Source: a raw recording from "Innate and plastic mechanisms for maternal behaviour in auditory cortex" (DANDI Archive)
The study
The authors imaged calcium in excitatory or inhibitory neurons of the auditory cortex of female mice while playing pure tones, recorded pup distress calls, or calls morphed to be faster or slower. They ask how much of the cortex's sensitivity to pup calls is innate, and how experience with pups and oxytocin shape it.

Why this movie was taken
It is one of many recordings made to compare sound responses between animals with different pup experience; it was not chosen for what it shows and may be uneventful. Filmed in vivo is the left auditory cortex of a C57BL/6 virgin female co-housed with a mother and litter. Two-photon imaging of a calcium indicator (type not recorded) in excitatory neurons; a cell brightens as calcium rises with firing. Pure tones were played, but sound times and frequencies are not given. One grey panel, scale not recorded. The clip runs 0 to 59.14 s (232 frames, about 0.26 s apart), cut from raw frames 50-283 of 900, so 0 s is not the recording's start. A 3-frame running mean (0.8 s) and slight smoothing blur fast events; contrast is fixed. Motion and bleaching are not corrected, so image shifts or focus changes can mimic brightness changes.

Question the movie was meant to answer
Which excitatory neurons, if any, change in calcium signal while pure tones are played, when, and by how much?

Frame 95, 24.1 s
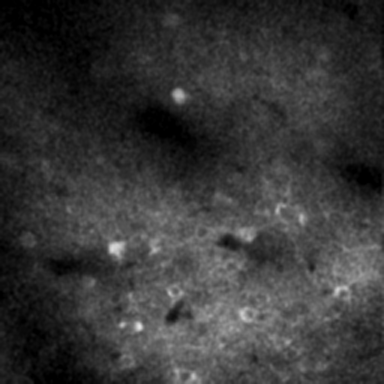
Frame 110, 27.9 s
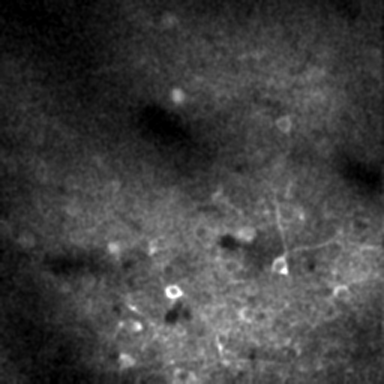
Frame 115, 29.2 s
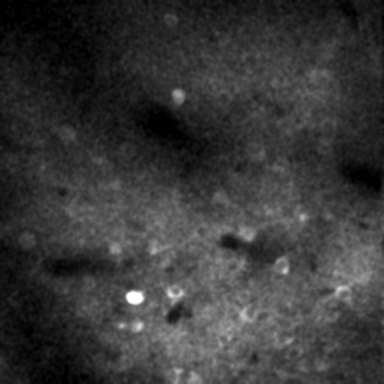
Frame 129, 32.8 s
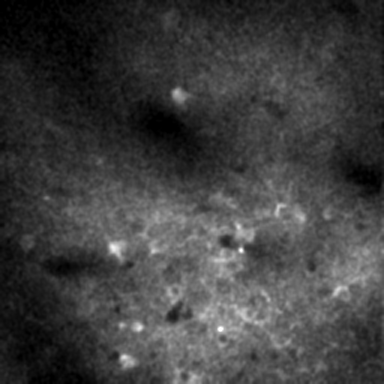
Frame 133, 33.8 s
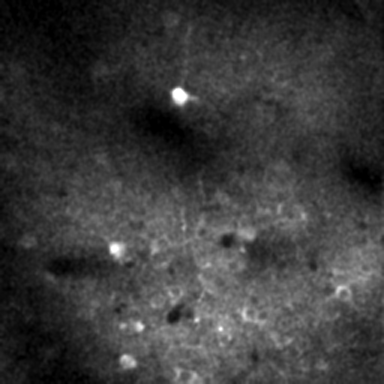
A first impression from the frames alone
Some cycles the burster skips are taken by another group. Seen in notes and frames: on the 5.13 s lattice the burster is silent near 17.9 and 33.3 s and not yet active near 59 s. These are when the band soma rises, with the upper soma near 17.7 and 33.0 s and with the angular neurites near 32.8 and 58.9 s. In the burster's strong cycles near 7.8, 28.2, 43.5, 48.7 and 53.9 s the band soma has no fresh peak. Two lattice slots, about 12.8 and 38.2 s, contain little. Established: auditory neurons are frequency tuned. Inference: a shuffled tone series at a fixed interval, with two differently tuned groups and a few ineffective tones, would give this complementary pattern. Mutual inhibition between ensembles would also do so.

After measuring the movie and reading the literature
Two cell groups answer different tone cycles
In a 59-second clip of mouse auditory cortex, strong responses came about every 5.12 seconds and two sets of cells took different turns, which is what ordinary tuning to different pitches would give, although the sounds themselves are not recorded and weaker responses cross between the sets.

Auditory cortex neurons usually answer only part of the sound range, so a shuffled tone series should light up different cells on different trials. The first reader saw one cell burst repeatedly and a second group fire in cycles it skipped. What decides the meaning, the tone list and the full 900 frames, is missing. That each cycle is a tone is therefore inference.

The rhythm is there. The best period is 20 frames, 5.12 s (p = 0.038 after searching periods), and 35 of 51 automatically detected onsets lie within two frames of it. It survives removing the burster (29 of 45) and changing thresholds. Its phase matches multiples of 20 raw frames. Sixteen onsets are off it.

Strong responders divide as described. The burster fires in 6 of 12 slots. The band and upper somata share two others, and the angular neurites use one of these and a third. At the strict threshold 10 ROIs split six to four with none in both sets, a split seen in 0 of 3,000 shuffles even after allowing for choosing groups afterwards.

The claim then needs narrowing. At lower thresholds 1 of 16 to 6 of 27 cells respond in both sets and the two blocks merge. Simple overlap tests are borderline or negative: p = 0.045 for pooled groups, 0.09-0.5 for the burster against single cells, and 0.12 or 0.003 for opposing pairs. The band soma has only 2 of 4 strict onsets on the rhythm. At 24.1 s it starts with the angular neurites, 1.3 s after a weak burster response, so both groups fire in one cycle. The 38 s slot, called nearly empty, recruits a third set.

Processing does not explain the rhythm: a 3-frame mean cannot make a 20-frame period, brightness does not follow image movement, and no frames are frozen. The mean does blur onsets by about a frame, clipping hides peak sizes, and a 12-cycle excerpt could exaggerate exclusivity.

Ordinary frequency tuning with graded overlap, plus unlocked activity, is the best reading. Mutual inhibition is untested and unnecessary. Neighbouring cells with different frequency preferences are established in mouse A1 (PMC7331716), and driving a tuned ensemble left non-co-tuned cells unaffected (PMC12685297). Ensembles shared by spontaneous and evoked activity are also known (PMC6017807). Nothing new in kind remains.

None of the four other movies shows this lattice, and the same-mouse movie shows different cells. The source paper could not be opened.

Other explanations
1. Intrinsically coupled group B, partly independent of tones (8% as the main account; may coexist). For: band soma and angular neurites start together off the lattice at 24.1 s; the chance of such a coincidence is about 0.03, uncorrected and picked afterwards. Against: one event only.
2. Chance or short excerpt (5% for the pattern as a whole, about 20% for strict exclusivity in the full recording). For: 12 of about 45 cycles; p = 0.045 on group slots; bridging cells appear as the threshold falls. Against: strict-threshold block test 0 of 3,000 shuffles.
3. Mutual inhibition between ensembles (3%). For: 0 of 10 strong ROIs in both sets. Against: bridging cells, both groups in one cycle, and no clear burster dip in B slots; the needed test, same-frequency trials, cannot be run.
4. Trial variability or adaptation to one repeated tone (3%). Against: different cells, not only amplitudes, respond in different slots.
5. Motion, focus or splicing (1%). Against: a check.

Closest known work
Nearest opened: PMC7331716 (passages), two-photon tone responses in awake mouse A1. Same: nearby neurons with different frequency preferences. Differs: known frequencies, many fields; pair signal correlations biased positive. What is left as new here: nothing in kind, only this clip's example.
PMC12685297 (passages opened): co-tuned and non-co-tuned neurons intermingled; stimulating co-tuned cells reduced other co-tuned cells and left non-co-tuned cells unaffected. Bears against simple inhibition between differently tuned ensembles. Differs: holographic stimulation.
PMC6017807 (passages opened): coordinated ensembles in anaesthetised rat A1, about 72% of spontaneous and evoked ensembles matched. Resembles the possible off-lattice group B event. Differs: spikes, broadband sounds.
PMC4697675 (abstract only): a model, citing imaging in which local auditory populations fall into few discrete states.
PMC8387235 (passages opened): related laboratory work; pseudo-random tones at 0.5-1 Hz to locate cortex, not every 5 s.

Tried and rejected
The 38.1 s slot as empty (rejected). The band soma as lattice-locked (rejected: 2 of 4 strict onsets). Exclusivity as threshold-independent (rejected). Motion as source (rejected). Matching cells to the same-mouse movie (not possible by eye). A common 20-frame lattice in other movies (not found). A broad-window slot test on botcell and s156 was uninformative because their baselines fluctuate. A binomial test on the 51 onsets was run but not used, because co-active cells are not independent.

